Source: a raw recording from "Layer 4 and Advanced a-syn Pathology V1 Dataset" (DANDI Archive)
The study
Alpha-synuclein preformed fibrils (PFFs), which seed Lewy-like aggregates, were injected into mouse primary visual cortex (V1), and neuronal calcium was imaged there in vivo: in layer 4 at 3-6 months after injection, and in other mice at an advanced stage of pathology.

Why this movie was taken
It is one of many runs collected to follow V1 activity, with or without visual stimulation. This is a visual stimulation run (DG, read as drifting gratings; stimulus times not stored) in a live Scnn1a-Cre:GCaMP8s mouse, 3 months after injection. The file does not say whether it received fibrils or was a control. Two-photon imaging shows GCaMP8s, targeted mainly to layer 4 excitatory neurons; it brightens when they fire and does not label aggregates. Left: fluorescence. Right: rise above baseline (dF/F against each pixel's 30th percentile; black 0%, white +61%) in the same field; fine speckle is noise, embossed edges are tissue motion. The clip is a 59.6 s excerpt (raw frames 413-1012 of 1500, at 10 Hz), four averaged per frame, so 0.4 s per frame and brief events are blurred. Frames were rigidly aligned and smoothed; contrast is fixed. Scale not recorded; the view may be rotated or mirrored.

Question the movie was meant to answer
Which neurons in this field change their calcium signal during the visual stimulation run, when, and how are the changes distributed in space and time?

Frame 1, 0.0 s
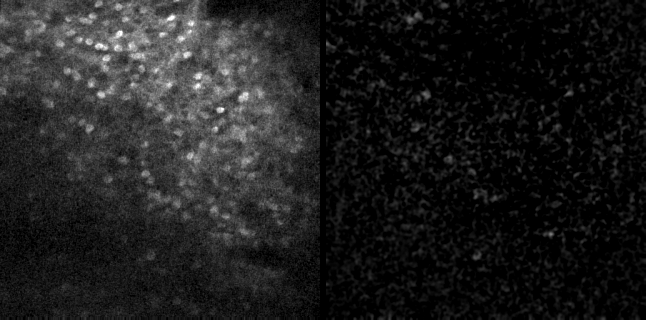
These are excitatory neurons of mouse primary visual cortex, mainly layer 4 cells, which carry the calcium sensor GCaMP8s. Layer 4 is the main target of visual thalamic input and passes that signal on, largely to layers 2/3. When one of these neurons spikes, voltage-gated channels admit calcium, which binds the sensor and brightens the soma; the signal then decays as calcium is pumped out. In healthy mouse V1, many such cells prefer particular grating orientations or directions, and neighbours with different preferences are intermingled, so a grating should recruit a scattered subset. The wider study asks whether seeded alpha-synuclein pathology alters this activity, but this animal's treatment is unknown and aggregates are not visible here.

At this moment the population is mostly near baseline. Dozens of compact somata sit in a dense, hazy band of labelled tissue, the haze probably neuropil and out-of-focus cells, while adjoining tissue holds few visible cells, perhaps because of uneven expression, a tilted plane or overlying vessels. Their resting brightness mixes sensor level with calcium, so bright cells need not be active. The dF/F map shows only a few isolated, soma-sized, weak rises above noise, consistent with sparse firing or decaying earlier transients; there is no synchronous response.

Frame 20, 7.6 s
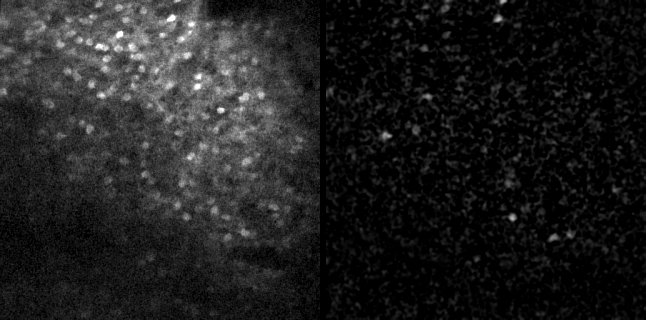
Individual layer 4 neurons are now firing in a shifting sequence, so activity passes between small, scattered subsets and the somata do not rise together. By 1.2 s a loose group near the lower edge of the labelled band shows modest calcium rises. One of these cells stays raised to 2.8 s, fades, and rises again by 6.4-7.6 s, suggesting two separate bouts of spiking. A soma in the upper band is strongly raised from 3.6 to 5.6 s but near baseline by 6.4 s, while its immediate neighbour rises at 1.2 s and again at 5.2-6.4 s. Another upper cell builds from 4.0 s, peaks around 5.2 s and is fading now; a third is bright only at about 4.8-5.6 s. A lower-band soma fires briefly at 6.8 s.

Neighbours with different timing fit intermingled orientation preferences, but spontaneous firing is equally possible for most of these cells. A diffuse lift peaks near 2.8 s and again near 6.4 s, and one soma at the dense band's margin brightens modestly with both, at 2.8-3.2 and 6.8-7.2 s. Shared visual drive reaching neuropil and this cell could do that; axial movement could also lift the haze. The streaky texture at 2.4 s is probably motion.

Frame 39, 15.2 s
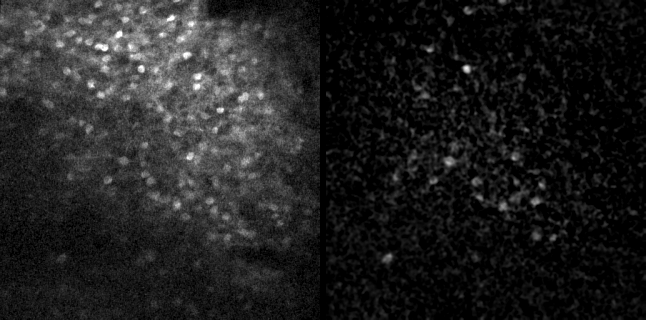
Firing keeps moving between small subsets of layer 4 neurons, now with clearer single-cell bursts. Two well-separated upper-band cells are raised together at 8.8-10.0 s, one of them already active at 7.6 s, and both have largely decayed by 11.2 s. At 12.0-12.4 s a soma near the middle of the upper band and another at the dense band's margin fire together. The margin cell fades by 13.6 s, whereas the upper one dips at 12.8 s, peaks as the strongest response of the interval at 14.0 s and is fading now, so it probably fired two bursts, each followed by calcium clearance. From 13.6 s a loose group toward the lower edge is modestly raised; its raw appearance also changes, so a slight focus shift could contribute. An isolated soma in the sparse tissue rises at 15.2 s, hinting that dim, sensor-bearing cells lie there.

The broad lift has recurred near 2.8, 6.4, 10.0 and 14.4 s, about every 4 s, and the margin soma raised with the first two lifts rises again at 10.8 and 14.8 s. Other grating runs share a 4 s rhythm, while two spontaneous runs lack it, so it probably follows the stimulus cycle. The lift scales with labelled fluorescence, fitting a pooled neuropil response; moving gratings drive neuropil more reliably than neighbouring somata in layer 2/3 (PMC5519560).

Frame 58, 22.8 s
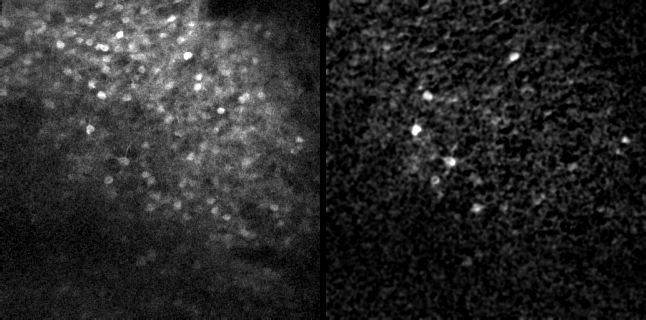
Several layer 4 neurons along the margin of the dense band have just brightened together, the clearest near-simultaneous recruitment so far, and they do so on the 4 s beat of the broad lift. Three of them are near or only slightly above baseline at 21.6 s and strongly raised now, as bursts of spikes in each could produce. One is the soma that rose on earlier beats; another shows thin processes, probably proximal dendrites, and also rose at 15.2 and 19.2 s, one cycle apart. A weaker neighbour is ring-shaped, as expected when the sensor fills cytoplasm but not the nucleus. Repeated timing makes a shared visual drive the most likely cause. Streaky texture and a slightly displaced frame show that the tissue also moved, so the rise may be exaggerated.

Beforehand, the earlier lower-edge group had largely faded by 16.4 s, leaving a tight cluster that then declined. One upper-band soma rose at 17.6 s, weakened at 19.2 s and has stayed raised from 20.4 s, suggesting renewed, sustained firing. A far-left upper cell was strong only around 20.4 s, while a cell at the opposite side peaked at 21.6 s and is decaying.

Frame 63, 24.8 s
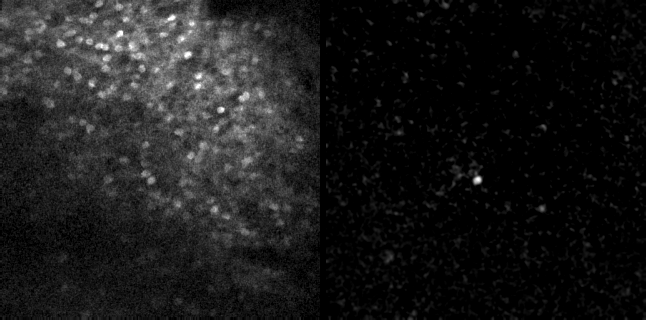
The margin neurons' near-synchronous activity has collapsed, and firing has narrowed to one nearby layer 4 neuron. The margin cells lose much of their rise by 23.2 s, and the two nearer the dense band are almost at baseline by 23.6-24.0 s, while the process-bearing cell fades more slowly and is faint by 24.0 s. Brief firing followed by calcium clearance could produce this, and GCaMP8s can decay within about a second. The diffuse lift falls at the same time, on schedule for the 4 s rhythm, so its fall probably marks the end of that cycle's drive; the return of the displaced tissue may sharpen the apparent decay.

The new responder lies just beyond the process-bearing cell. It appears at 23.6 s, is strongest at 24.0-24.4 s and is only slightly weaker now. Because it brightens while the surrounding signal falls, a real spike burst is more likely than a field-wide artefact. It is the same margin neuron that fired at 12.0-12.8 s, at the same point of the 4 s rhythm, three cycles earlier. That suggests a visual response with a different preferred phase or direction from its neighbours, though two bouts could match by chance. The upper-band soma raised since 20.4 s has also ended its bout.

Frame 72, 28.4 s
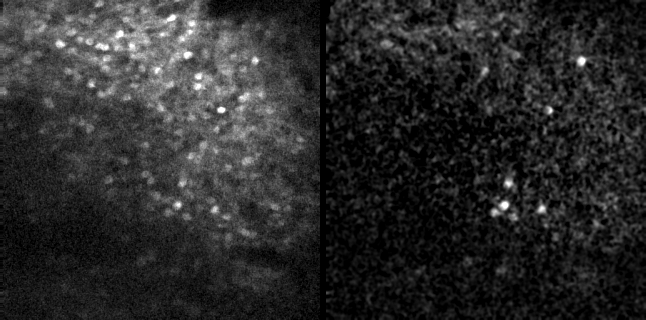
Activity has moved from one layer 4 neuron to a tight group at the lower edge of the dense band. The earlier responder decays through 25.6-26.0 s, with at most a faint second rise at 26.4 s. A soma in the sparser tissue then brightens at 26.4-27.2 s and is near baseline by 28.0 s, which fits a short spike burst.

The lower-edge cells begin rising by about 26.8 s; a central soma with dimmer neighbours and a cell farther along the edge are strong at 28.0-28.4 s. Another soma just above them joins now. Similar tuning, common thalamic drive or local excitation could link them, and a shared cortical state fits too. Two neurons higher in the band rise separately, one strong from 27.6 s and already weaker, the other only now.

The broad lift at 26.4 s arrives on the 4 s beat and is probably part of the stimulus-linked neuropil rhythm. The lift at 28.4 s comes about two seconds early for the next beat, with the frame slightly displaced, so movement or a change of state is more likely there. The newest responses are therefore less certain than the cluster, which was already active at 28.0 s with less background lift.

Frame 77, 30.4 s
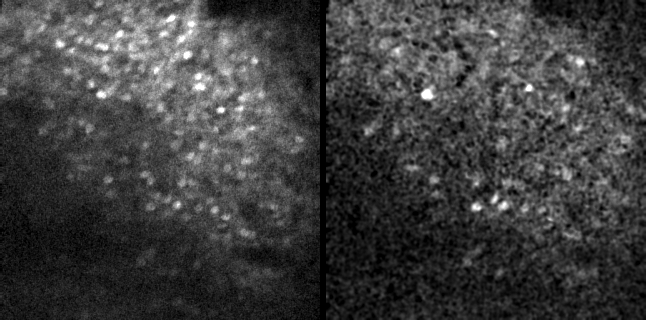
The lower-edge layer 4 group stays active while its membership changes, and other neurons fire in short, staggered bouts. The central soma remains raised through 30.4 s, about three seconds after the group began brightening. Since GCaMP8s can decay faster than that, continued or repeated spiking is more likely than one slow decay. The soma just above the group fades by 29.2 s, whereas a neighbour along the edge strengthens from 29.6 s. Sustained drive reaching cells with different tuning could explain this, as could a shared cortical state.

Higher in the band, one neuron fires strongly at 29.2-29.6 s and is fading now. A sparse-tissue soma peaks around 30.0 s and quickly fades. The margin neuron that has been rising with the 4 s rhythm then brightens abruptly at 30.4 s, giving the strongest new response, probably a visually driven burst. The broad lift has grown since 28.4 s to the largest so far, about 14% above the usual fluorescence. It crests on the beat but lasts longer than earlier lifts and the tissue is moving, so arousal or running may be adding to the visual response; locomotion raises V1 pyramidal responses in other mice (PMC5030095). Weaker simultaneous rises are less certain.

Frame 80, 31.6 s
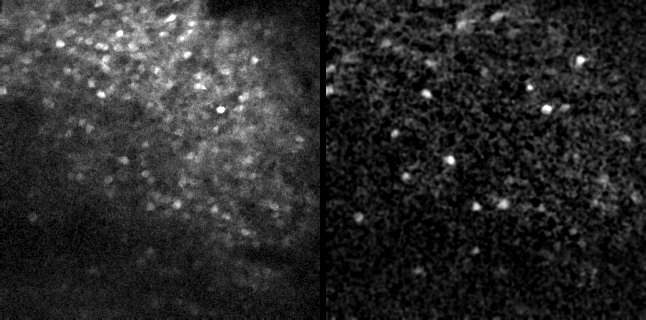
Layer 4 firing has spread to several widely separated neurons, while the lower-edge group persists with fewer members. A soma in the sparser tissue and another in the dense band both brighten abruptly by 31.2 s and remain strong now, consistent with spike bursts starting within the same fraction of a second. The sparse-tissue soma is the process-bearing cell that rose at 15.2, 19.2 and 22.8 s, again near the same point of the 4 s rhythm. A cell at the band's far edge, weakly raised at 30.4 s, strengthens alongside them, and fainter sparse-tissue somata follow, two of them clear only now. Because the diffuse lift drops sharply at 31.6 s while these compact signals persist, true calcium entry is more likely than a field-wide artefact. Similarly driven cells scattered through V1 could respond together this way; a shared cortical state would look the same.

The rhythmic margin neuron peaks at about 30.8 s and then declines gradually, as calcium clearance after a burst would produce. In the lower-edge group, one soma between the two strongest fades after 31.2 s, while the central soma and its neighbour along the edge hold most of their rise, probably through continued spiking.

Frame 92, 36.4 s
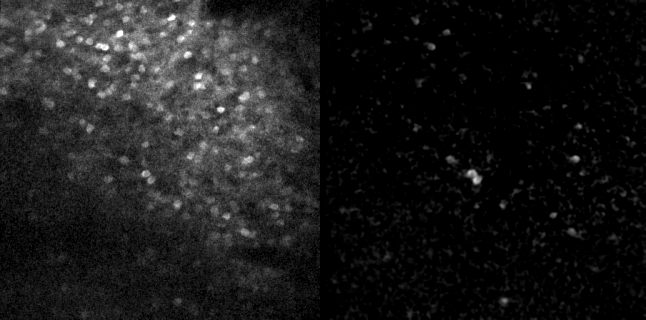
Layer 4 activity passes between neighbouring neurons, then the population quietens and an adjacent pair starts to fire. The dense-band soma bright at 31.6 s is fading by 32.4 s, and so is its sparse-tissue partner, as expected after short bursts. The dense-band cell's neighbour strengthens as it fades, peaks near 33.2 s and stays raised through 34.8 s. A nearby soma higher in the band is active from 32.4 to 35.2 s, so its firing was probably repeated.

Two lower-edge members keep responding until about 35 s with changing relative strength, and two more cells farther along are strong at 34.0 s, as the broad lift returns on its 4 s beat. An upper-band soma then peaks at 35.2 s.

By 35.6 s most of these signals have weakened. The new pair, near the dense band's margin, appears at 36.0 s and stands out against a very quiet background at 36.4 s, so real calcium entry is likely. One of the two is the margin neuron that fired at 12.0-12.8 and 23.6-25.2 s, so its bouts have come about 12 s, or three cycles, apart. A response to a recurring stimulus fits, though the grating order is unknown; its abutting partner may share that drive or local coupling.

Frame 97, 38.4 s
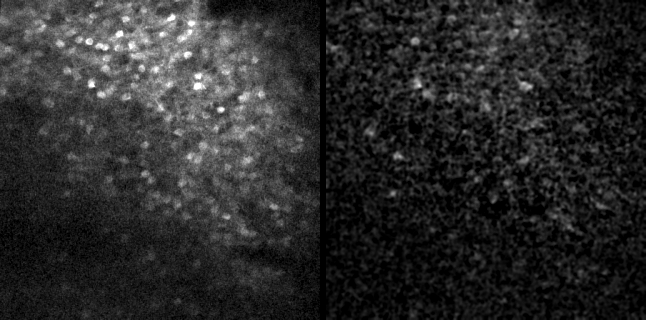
The adjacent pair's shared bout ends quickly, and no comparably clear layer 4 response replaces it. Both cells have lost much of their rise by 36.8 s and are faint by 37.2 s, as calcium clearance after a short burst would produce; one is weakly raised again at 37.6 s, perhaps through a few more spikes. The quiet at 36.8-37.2 s is the deepest trough of the 4 s rhythm so far. Even the background speckle disappears, so pooled neuropil activity has probably dropped along with the somata, and any field-wide dimming would also speed the pair's apparent decay and hide weaker firing.

From 38.0 s the signal lifts everywhere, in step with the labelled fluorescence, and crests at 38.4 s on the expected beat. Stimulus-linked neuropil input is therefore the likeliest cause, and it is greatest in the upper dense band, where labelled processes are most abundant. Above this background, one upper-band neuron, already faintly raised at 36.4-37.2 s, strengthens, and another brightens at 38.4 s with a sparse-tissue soma. These modest rises may be real spiking, but are less secure than the pair's.

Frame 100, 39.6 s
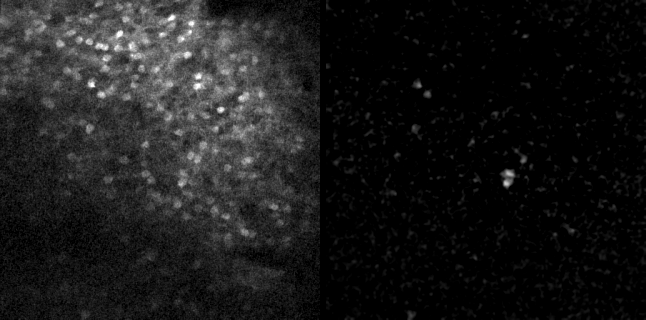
Layer 4 firing has concentrated in two small groups of neighbours, with members joining in turn. In the lower dense band, one neuron brightens abruptly at 38.8 s, an abutting neuron joins by 39.2 s, and both stay strong at 39.6 s, while a third nearby cell is only weakly raised. The second neuron's later rise probably reflects spiking that began a few hundred milliseconds after the first. Shared thalamic drive with different tuning or local excitation could produce this, but so could chance, and closely touching cells can bleed signal into each other.

In the upper band, a neuron already active at 38.4 s is joined by its neighbour, strong at 38.8 s; both then fade, consistent with calcium clearance. The neighbour is the rhythmic margin neuron, which also rose at 30.8 and 34.8 s, so it keeps firing just after each crest of the 4 s lift and is probably answering the stimulus itself.

Both pairs stand out as the broad lift collapses, so real calcium entry is likely. The other upper-band response and the sparse-tissue one largely vanish; field-wide dimming may exaggerate their decay.

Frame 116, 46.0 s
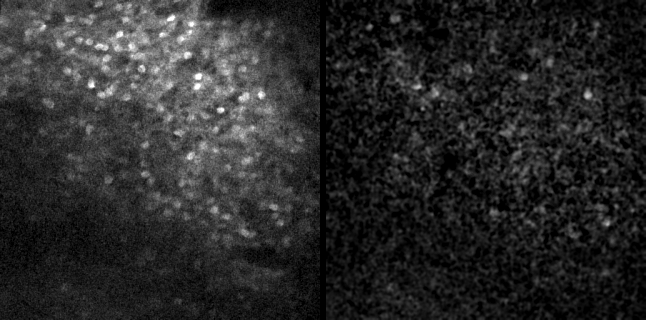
Layer 4 activity moves from the lower pair through several scattered cells to another adjacent pair, and some upper-band neurons respond repeatedly. The lower pair stays strong through 40.8 s and is faint by 41.6 s, as a bout of spiking followed by calcium clearance would produce. Lower-edge cells are then modestly raised, and at 42.4-42.8 s separate upper-band somata brighten as the 4 s lift returns. Two touching cells at the dense band's margin are strong at 44.0 s and decay by 44.8 s. They are the pair that fired together at 36.4 s, two cycles earlier, so their partnership is repeatable. Shared input could link them, but signal bleed could exaggerate it.

One neuron of the upper pair, faint at 40.8 s, is raised again at 42.8, 44.0 and now, probably through renewed spiking. A far-edge neuron raised at 42.8 s is also raised now. Beside one 42.8 s responder, its immediate neighbour is weakly raised instead, fitting mixed tuning or independent firing. The near-darkness at 44.8 s and the broad lift now are the trough and crest of the same rhythm. Weak rises now are hard to separate from that neuropil signal, and 44.8 s need not be silence.

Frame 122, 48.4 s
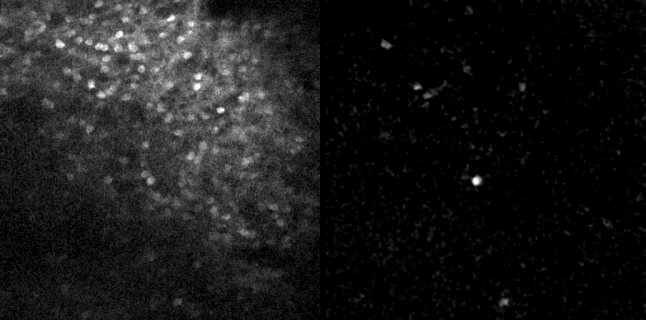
Layer 4 firing passes from an adjacent pair in the upper band, the pair noted at 38.8 s, to a neuron bordering the sparser tissue. In the pair, the rhythmic margin neuron strengthens from 46.4 s, peaks at 46.8 s and declines through 47.2-47.6 s, consistent with a spike burst followed by calcium clearance. That peak comes two cycles after its 38.8 s burst, again just after the crest of the lift. Its partner stays modestly raised throughout, so the two share activity but differ in strength. Across the band, another neuron is strong only at 46.8 s and nearly gone by 47.2 s, as a brief burst would produce.

The border neuron is weakly raised at 47.6 s, then strong at 48.0 s and now. It persists as the background collapses, so its own spiking is more likely than a focus shift. It is one of the two cells that fired together at 36.4 and 44.0 s, and again it fires in the trough of the 4 s rhythm. This time the partner touching it stays near baseline, so the two can fire independently and bleed alone does not explain their shared bouts. A distant sparse-tissue soma is also raised at 48.0-48.4 s. An upper-band cell peaks at 48.0 s; dimming and movement may exaggerate its fade now.

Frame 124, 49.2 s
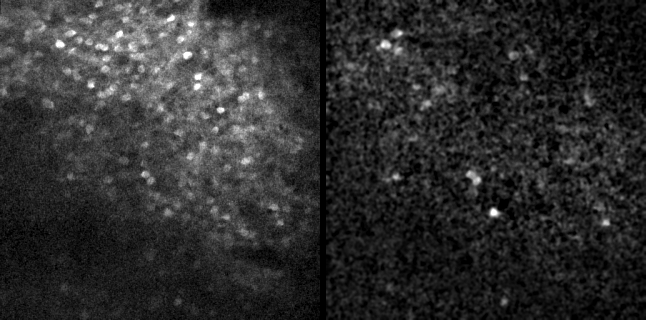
Layer 4 firing is passing along the edge of the dense band: the border neuron's bout wanes as its touching neighbour and another nearby edge neuron become active. The border neuron weakens by 48.8 s but is still raised now, whereas its neighbour, near baseline until 48.8 s, has brightened. Staggered drive, local excitation or independent spontaneous firing could produce this order, with some signal bleed between the touching cells. The other edge neuron rises abruptly to become the strongest response now, probably a spike burst.

In the upper band, one soma stays raised throughout and strengthens, and two immediate neighbours join it now. A far-edge neuron, already modestly raised at 48.8 s, also grows stronger, while the distant sparse-tissue soma remains weakly active. The broad lift returns steeply now, close to its 4 s beat, so it is probably mostly the stimulus-linked neuropil response. The upper neighbours and a second, newly raised sparse-tissue soma barely exceed it and are less certain than the strongest edge response, which clearly does.

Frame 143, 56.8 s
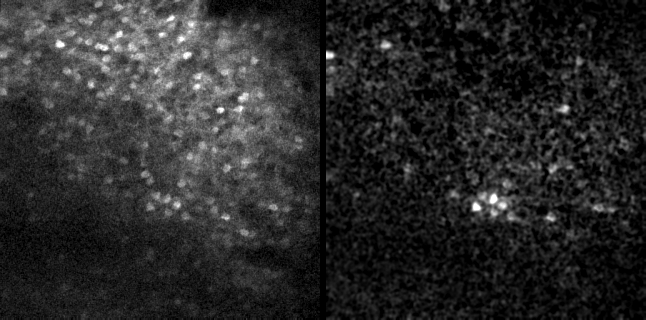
Layer 4 firing along the edge of the dense band has gathered into a tight cluster of neighbouring neurons, one of the densest local recruitments so far. The edge neuron strong at 49.2 s fades by 51.6 s, brightens again at 52.8 s, then gives way to a nearby cell strong at 54.4 s. That cell is weaker at 55.6 s as another neighbour joins. Now it is strong again, with a newly bright soma between the two and weaker cells around them. Because members rise at different times, staggered spiking is likely; common thalamic drive or local excitation could link them. Several also look crisper in the raw view, so a focus shift may add to the response.

Elsewhere, a far-edge neuron, near baseline at 51.6 s, switches on abruptly at 52.0 s and stays strong to now, with one slight dip at 56.0-56.4 s, suggesting sustained or repeated firing. The rhythmic margin neuron rises again at 50.8 and, more weakly, 54.8 s, keeping its 4 s spacing. The upper-band soma dips at 51.6 s and then returns, though partial dimming of the field may exaggerate that dip. Two neighbouring cells across the band are raised at 55.6 s, but only one remains, fitting independent firing after brief shared activity. Streaks at 52.8 and 54.8 s show tissue motion.

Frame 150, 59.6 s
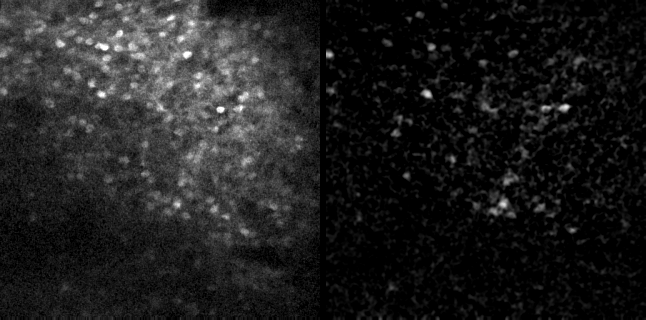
The tight edge cluster of layer 4 neurons ends its shared bout unevenly while firing passes to separate cells. Its two strongest members hold through 57.6 s; by 58.4 s one has nearly returned to baseline while the other is weaker. This loss occurs as the background lifts, so calcium clearance after spiking slowed is more likely than field-wide dimming. Another member stays modestly raised and is the cluster's clearest remnant at 59.6 s. Two edge cells farther along peak in turn, near 57.6 and 58.4 s, as brief bursts would produce.

The rhythmic margin neuron, near baseline at 57.6 s, is strong by 58.4 s, peaks near 58.8 s and then decays, once more just after the crest of the 4 s lift; two neighbours higher up follow by 59.2 s. Across the band, a neuron active until 58.0 s is near baseline by 58.8 s, then returns at 59.6 s with a weaker neighbour against a dim background, so renewed spiking is likely. The far-edge neuron's long bout is fading. Across the clip, small, changing subsets fire, sometimes in local clusters, over a 4 s rhythm that is probably visual. Cells locked to it are likely driven by the stimulus; for the irregular ones, tuned responses and spontaneous firing cannot be told apart.

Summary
Layer 4 excitatory neurons of V1 receive visual thalamic input and pass it mainly to layers 2/3. Spiking admits calcium, which brightens GCaMP8s, and clearance then dims it. Here two patterns overlap. A field-wide rise and fall of about 7% recurs every 4 s, crests near 2.4-2.8 s of each cycle and scales with labelled fluorescence, as pooled neuropil driven by a repeating stimulus would. On top of it, small, changing subsets of somata fire. One margin neuron rises in nearly every cycle, just after the crest (clearest at 6.8, 10.8, 22.8, 30.8, 38.8, 46.8 and 58.8 s). Several margin neurons rose together at 22.8 s, on the beat, possibly exaggerated by movement, and firing narrowed to one neuron at 24.0-24.8 s. A lower-edge group was active, with changing membership, at about 27-35 s, during the largest and longest lift (28.4-31.2 s). Tight pairs followed at 36.4, 38.8-40.8 and 44.0 s, and an upper-band pair at 46.4-47.6 s. Firing then passed along the dense band's edge from 48 s, gathered into a cluster by 56.8 s, and broke up by 59.6 s. Many bouts ended within about a second, as bursts followed by calcium clearance would; others lasted several seconds.

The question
Largely answered for timing and place, partly for cause. Responses are scattered through the dense band, with recurrent local groups along its edge and a few cells in the sparser tissue; they are staggered, and many cells respond repeatedly. Stimulus times are missing, but the 4 s rhythm probably supplies the stimulus cycle: the same mouse's other grating run and two other mice's show it, one more weakly, and two spontaneous runs do not. About 13 of the 110 most active sites follow it here, against none in either spontaneous run. These are probably visually driven. That count misses neurons tuned to gratings shown only in some cycles; in other mice about 90% of layer 4 neurons respond to gratings (PMC7092962). For irregular responders, tuning and spontaneous firing cannot be separated, and weak rises at a crest may be neuropil. Pathology cannot be judged, since treatment is unknown and aggregates are unlabelled.

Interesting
First, the rhythmic margin neuron responds whatever the cycle, and the same site also follows a 4 s rhythm in the mouse's other grating run. It may be broadly tuned or driven by stimulus onset. Confidence in the rhythm is high, in a visual cause good but indirect; recover stimulus times, then compare its response across directions and blank trials.

Second, the neuron firing alone at 24.4 s also fired at 12.4, 36.4, 44 and 48 s, mostly in the trough of the rhythm and often 12 s apart. Its abutting partner, which is not the process-bearing cell of 22.8 s, joined at 36.4 and 44.0 s but not at 48.0 s. Opposite response phase and partly shared tuning could explain this. The recurrence is secure, the cause is not; align many trials to grating direction and correct for signal bleed.

Third, some activity outlasted a cycle: the lift at 28.4-31.2 s with the lower-edge group, and the far-edge neuron from 52.0 to about 59 s. Running or arousal, sustained drive or altered excitability are possible. Confidence is low on cause; test with running and pupil records, faster imaging, targeted electrophysiology, and known fibril and control mice.

